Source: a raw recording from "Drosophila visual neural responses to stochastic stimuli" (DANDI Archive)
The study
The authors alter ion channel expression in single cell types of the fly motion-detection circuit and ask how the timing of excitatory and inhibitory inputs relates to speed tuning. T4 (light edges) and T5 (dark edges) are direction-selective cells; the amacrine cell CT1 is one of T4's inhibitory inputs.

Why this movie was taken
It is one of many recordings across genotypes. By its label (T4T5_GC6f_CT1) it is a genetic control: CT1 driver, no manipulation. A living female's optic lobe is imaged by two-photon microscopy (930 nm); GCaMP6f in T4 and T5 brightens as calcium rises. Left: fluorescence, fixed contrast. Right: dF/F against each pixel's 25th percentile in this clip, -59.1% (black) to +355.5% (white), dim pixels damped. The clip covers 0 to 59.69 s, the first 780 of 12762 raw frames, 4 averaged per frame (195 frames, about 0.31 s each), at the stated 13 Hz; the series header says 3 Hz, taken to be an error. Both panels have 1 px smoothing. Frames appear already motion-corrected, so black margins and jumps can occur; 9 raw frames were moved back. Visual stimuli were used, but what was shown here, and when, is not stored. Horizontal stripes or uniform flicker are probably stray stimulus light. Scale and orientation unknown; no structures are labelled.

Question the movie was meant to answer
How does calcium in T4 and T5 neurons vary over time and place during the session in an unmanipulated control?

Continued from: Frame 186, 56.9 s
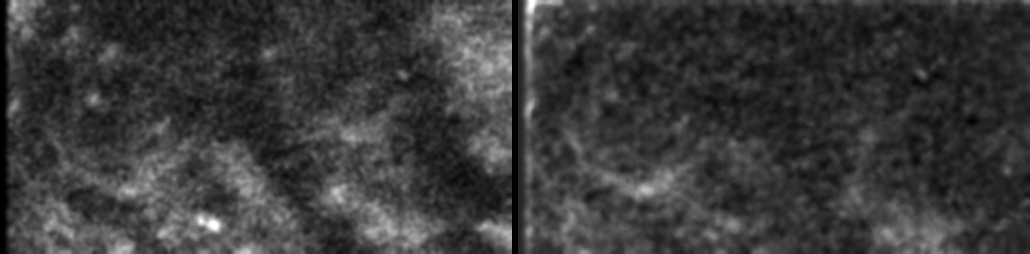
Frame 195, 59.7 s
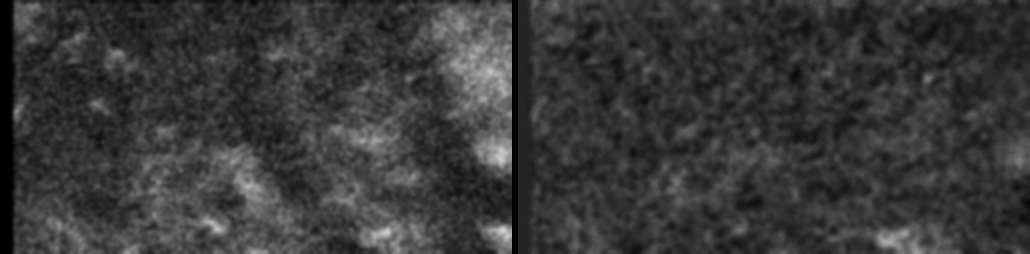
The T4/T5 group across the dark gap becomes the main active site and stays above half its peak for about 1.6 s, so its rise is more likely real calcium than a shift of tissue. It strengthens by 57.2 s, peaks at about 57.5 s and stays high at 57.8 s. It has narrowed to a compact core by 58.5 s, and only a weak remnant is left at 59.7 s. The tissue is offset by only a few micro-steps, and this region was raised for over a second from 8.6 and 32.3 s too, so prolonged or repeated input fits better than loss from the field, though its outer part lies at the margin.

The thin curved process fades by 57.8 s, before this group, and the central arch stays weakly raised almost to the end. The groups therefore overlap in time but peak in order along the margin, the same order as in the earlier episodes.

The even background light keeps rising, which supports a brightening screen. The rounded spot beside the dense patch gains slight dF/F, possibly through drift. Most other processes end near rest; the stimulus isn't stored, and CT1's contribution can't be inferred.

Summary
T4 and T5 compare neighbouring points in visual space; CT1, intact here, has nearly independent terminals in each column (PMC7069908). T4/T5 processes mostly stay near resting calcium, with brief responses, the largest of which cross the tissue in order. One sweep runs from the spot-side margin inward at 11.4–13.2 s, another at 24.0–24.9 s. Two run the opposite way, at 33.5–35.4 and 45.8–47.4 s. Groups along the opposite margin respond in sequence from 8.0, 31.7 and 56.0 s, about 24 s apart and in largely the same places. The dense patch keeps its outline throughout, so these aren't changes of plane. Missing image parts at 34.8 and 46.5–47.1 s hide some neurites, but not the sweeps. Orientation is unknown, so "spot-side" and "opposite" are labels only.

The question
The movie answers this well for time and place. Calcium rises for about 0.6–0.9 s at each place in a sweep, and up to about 1.6 s in the margin groups. Active rows advance by about a third to a half of the field per second. Between episodes, for example 14–20 and 36–45 s, most processes rest. The raised overall dF/F then is nearly the same in dim and bright structures, so it is probably screen light, not calcium. Other control flies are active at similar clip times, which makes a shared visual stimulus likely. Background light rises from 8, 32 and 56 s and falls from about 21 and 48 s, which suggests light edges alternating with dark ones, but the stimulus isn't stored. The movie cannot separate T4 from T5, assign layers or directions, or show CT1's effect without a comparison genotype.

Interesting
1. Sweeps reverse direction: two run inward, then two run outward. Edges moving first one way and then the other would explain this, driving oppositely tuned subtypes. At least one other control fly also reverses direction between the sweeps at about 12–13 and 47–48 s. Confidence in the sweeps is high; in the edge explanation, moderate. Test: align the stored stimulus with the activity and show each edge alone.

2. Margin groups outlast the sweeps: about 1.2–1.6 s against 0.6–0.9 s. Slower local motion, repeated input or different compartments could cause this. Confidence in the difference is moderate; in its cause, low. Test: repeat identical edges at several speeds while imaging identified T4 and T5 compartments.

3. The dense patch is bright but low in dF/F, even during sweeps. It may hold many neurites or much indicator, prefer other stimuli, or have steadily raised calcium absorbed into its baseline. Confidence in the pattern is high; in its cause, low. Test: a structural marker, four-direction stimuli and calcium-lifetime imaging.

